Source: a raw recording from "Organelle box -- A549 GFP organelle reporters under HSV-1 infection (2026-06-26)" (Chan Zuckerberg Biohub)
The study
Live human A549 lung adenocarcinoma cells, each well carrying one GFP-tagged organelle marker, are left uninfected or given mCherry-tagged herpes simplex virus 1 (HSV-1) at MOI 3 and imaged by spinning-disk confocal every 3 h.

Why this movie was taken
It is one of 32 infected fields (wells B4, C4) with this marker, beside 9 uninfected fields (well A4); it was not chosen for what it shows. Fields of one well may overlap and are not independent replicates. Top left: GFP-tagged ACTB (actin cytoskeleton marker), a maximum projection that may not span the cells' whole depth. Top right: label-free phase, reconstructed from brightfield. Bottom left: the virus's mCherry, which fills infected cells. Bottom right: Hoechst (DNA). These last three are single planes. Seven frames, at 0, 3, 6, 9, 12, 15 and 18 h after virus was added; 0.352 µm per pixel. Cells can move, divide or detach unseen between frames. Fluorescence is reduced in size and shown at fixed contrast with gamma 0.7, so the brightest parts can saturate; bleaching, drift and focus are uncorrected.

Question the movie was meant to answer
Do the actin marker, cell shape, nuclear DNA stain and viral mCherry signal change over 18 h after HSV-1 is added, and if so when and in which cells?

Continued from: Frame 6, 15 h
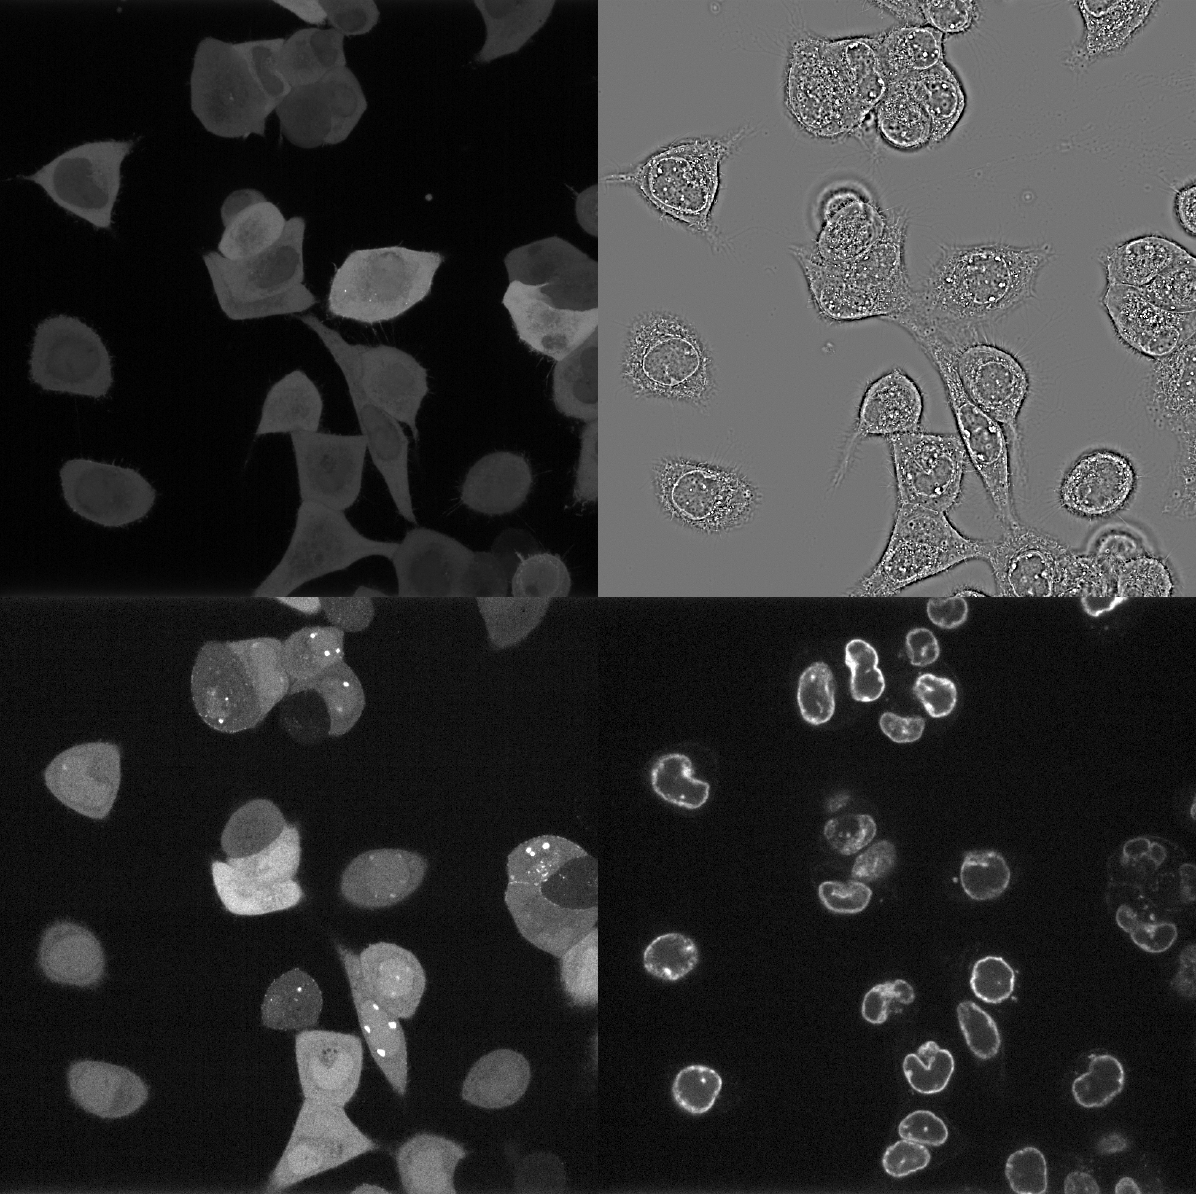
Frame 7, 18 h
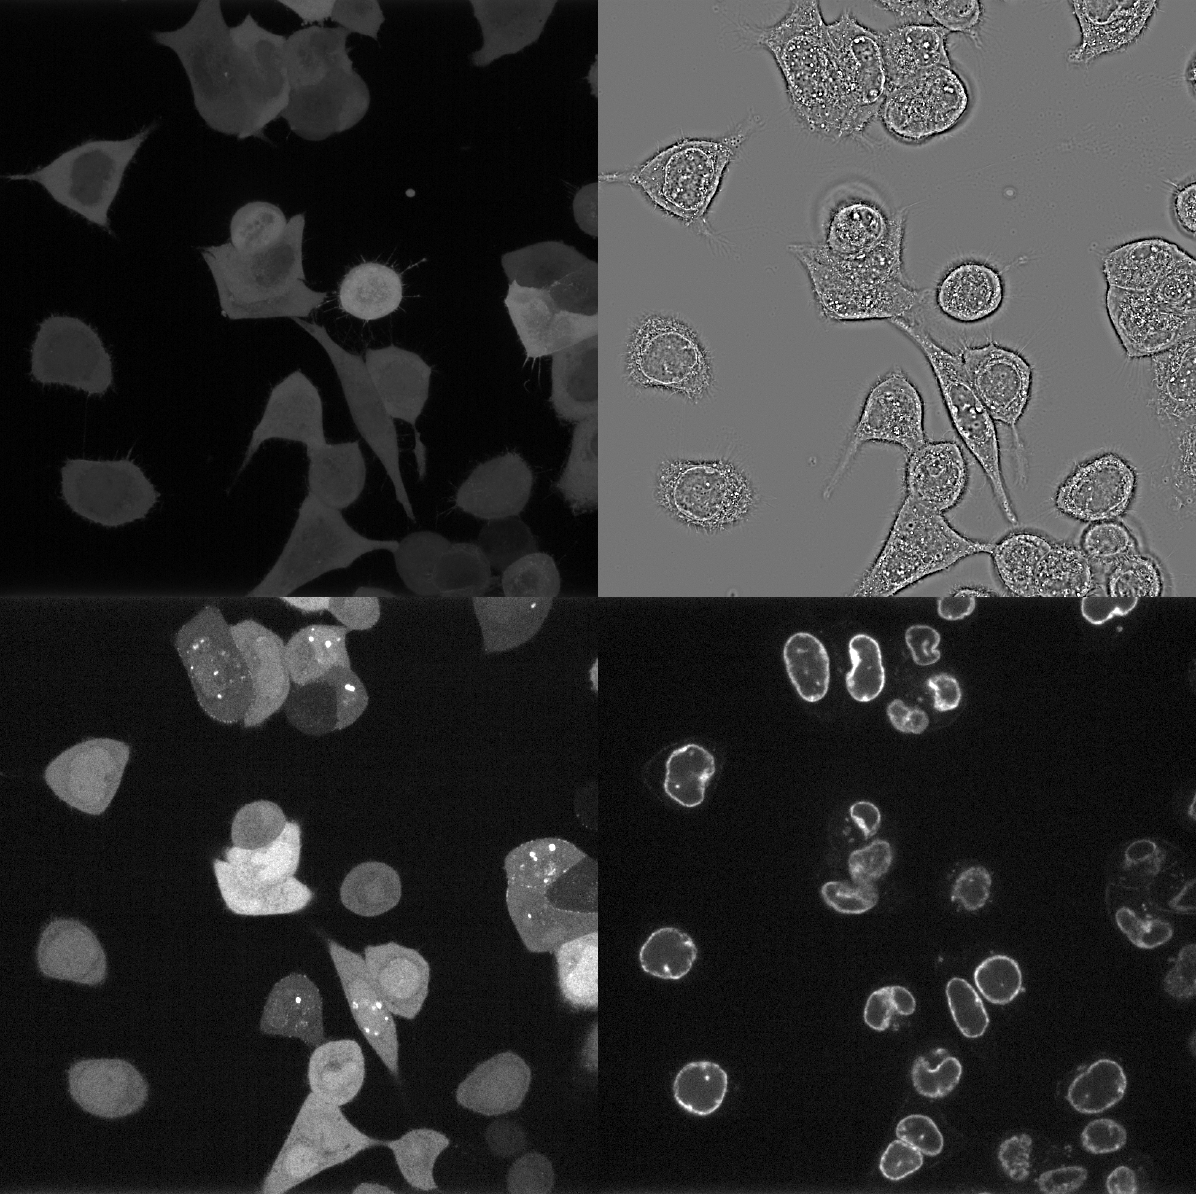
Late infection now combines extensive nuclear remodelling with cell shapes that remain reversible. The brightest GFP-ACTB cell, broad since 9 h, has balled up again, leaving long radial retraction fibres. Its nucleus looks smaller and ragged, though it may simply be cut at a different height. Although it has shrunk to the size of its 6 h ball (about 340 µm²), its GFP-ACTB is only about 57% as bright as then, so thinning does not explain the loss. Typical signal in uninfected fields falls only about 5–16% over the same 12 h, which suggests reporter loss beyond bleaching. HSV-1 shuts off host mRNA and transcription in other cells (PMC7925104), a plausible but untested cause here.

The cell with the heart-shaped nucleus has also rounded, while an uppermost-cluster cell has extended pointed processes and the once persistently round cell is now angular. Contractility and adhesion therefore still vary from cell to cell, without tracking mCherry.

Chromatin is a thin rim around a cleared interior in several cells. The isolated pair's nuclei have enlarged to about 330–340 µm² in section, from about 200 at 3 h, consistent with continued replication-compartment growth and the nuclear swelling measured in other cells (PMC6832731). mCherry has strengthened in the upper partner of the central pair, and its puncta have multiplied in the uppermost cluster. Most cells remain attached, so 18 h shows advanced infection without widespread detachment; uninfected fields instead approach confluence.

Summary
A549 cells balance adhesion and actin protrusion against actomyosin contraction, while HSV-1 uses the nucleus for transcription and DNA replication. At 0 h the cells were broad and mCherry-negative. By 3 h many had retracted, leaving GFP-ACTB-labelled strands that were probably retraction fibres; GFP-ACTB cover fell from about 53% of the field at 0 h to 27% at 6 h and stayed near 30%. In three uninfected fields cells instead spread to about 89–93% cover. Viral mCherry first became detectable at 6 h, unevenly, reached most cells by 9 h and generally strengthened through 18 h, although a few cells stayed dim. Several positive cells respread at 9–12 h, so the adhesion and protrusion machinery still worked during viral expression. Some later contracted again: the sheet-like cell by 15 h and the brightest GFP-ACTB cell by 18 h. From 6 h, more nuclei acquired a chromatin rim around a cleared interior, as expected if unlabelled replication compartments expanded, and the isolated pair's nuclei enlarged. mCherry grains lay inside a few cleared nuclei at 6 h, bright nuclear puncta stood out from 9 h, and nuclear enrichment was prominent from 12 h. Most cells remained attached at 18 h.

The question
Yes, all four readouts change. Viral expression is clearest: mCherry is absent at 0–3 h, patchy at 6 h, in most cells at 9 h and stronger at 15–18 h. Shape changes begin by 3 h, before detectable reporter, and partly reverse in some cells at 9–12 h. GFP-ACTB mainly reports retraction, edge fibres and thickness; its median also falls by about a third, against about 7–19% in uninfected fields, suggesting some reporter loss but not a change in filament amount. Clear chromatin rims occur in about a third of measured nuclei at 6 h and three quarters at 18 h, and in none in the uninfected fields. The plane matters: rims look weaker in the isolated cells at 15 h than at 12 or 18 h, and many uninfected nuclei are blurred. Retraction, clearing and mCherry are absent from the uninfected fields and recur in two other infected fields, one per infected well. This points to infection or its inoculum rather than imaging. All the controls share one well, and mock treatment is not stated. Three-hour gaps make some identities uncertain.

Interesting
1. The cells contract before any reporter is seen, and uninfected cells never do so as a population. An early viral or inoculum effect on contractility or adhesion is possible; in fibroblasts the virus lowers adhesion-gene transcription and many of the proteins by 8 h (PMC7925104), perhaps too slow for the 3 h change. Timing secure, cause open; test with mock and UV-inactivated inoculum, faster imaging, and myosin and adhesion markers.

2. mCherry puncta lie inside chromatin-cleared nuclei and build up in the spindle and two clusters but not the central pair; the sheet-like cell loses its own by 15 h. They could be viral assemblies or reporter aggregates. Confident of their place and increase, unsure what they are; test with capsid and ICP8 staining, electron microscopy and a virus carrying a different tag.

3. The brightest GFP-ACTB cell is a ball at 6 h, broad at 9–15 h and a ball of the same size at 18 h, but with only about 57% of its earlier signal. Its two roundings may differ in cause, and the loss exceeds typical dimming in uninfected fields. The sequence is fairly secure, viral shutoff speculative; test with an unrelated GFP reporter and a shutoff-defective virus.

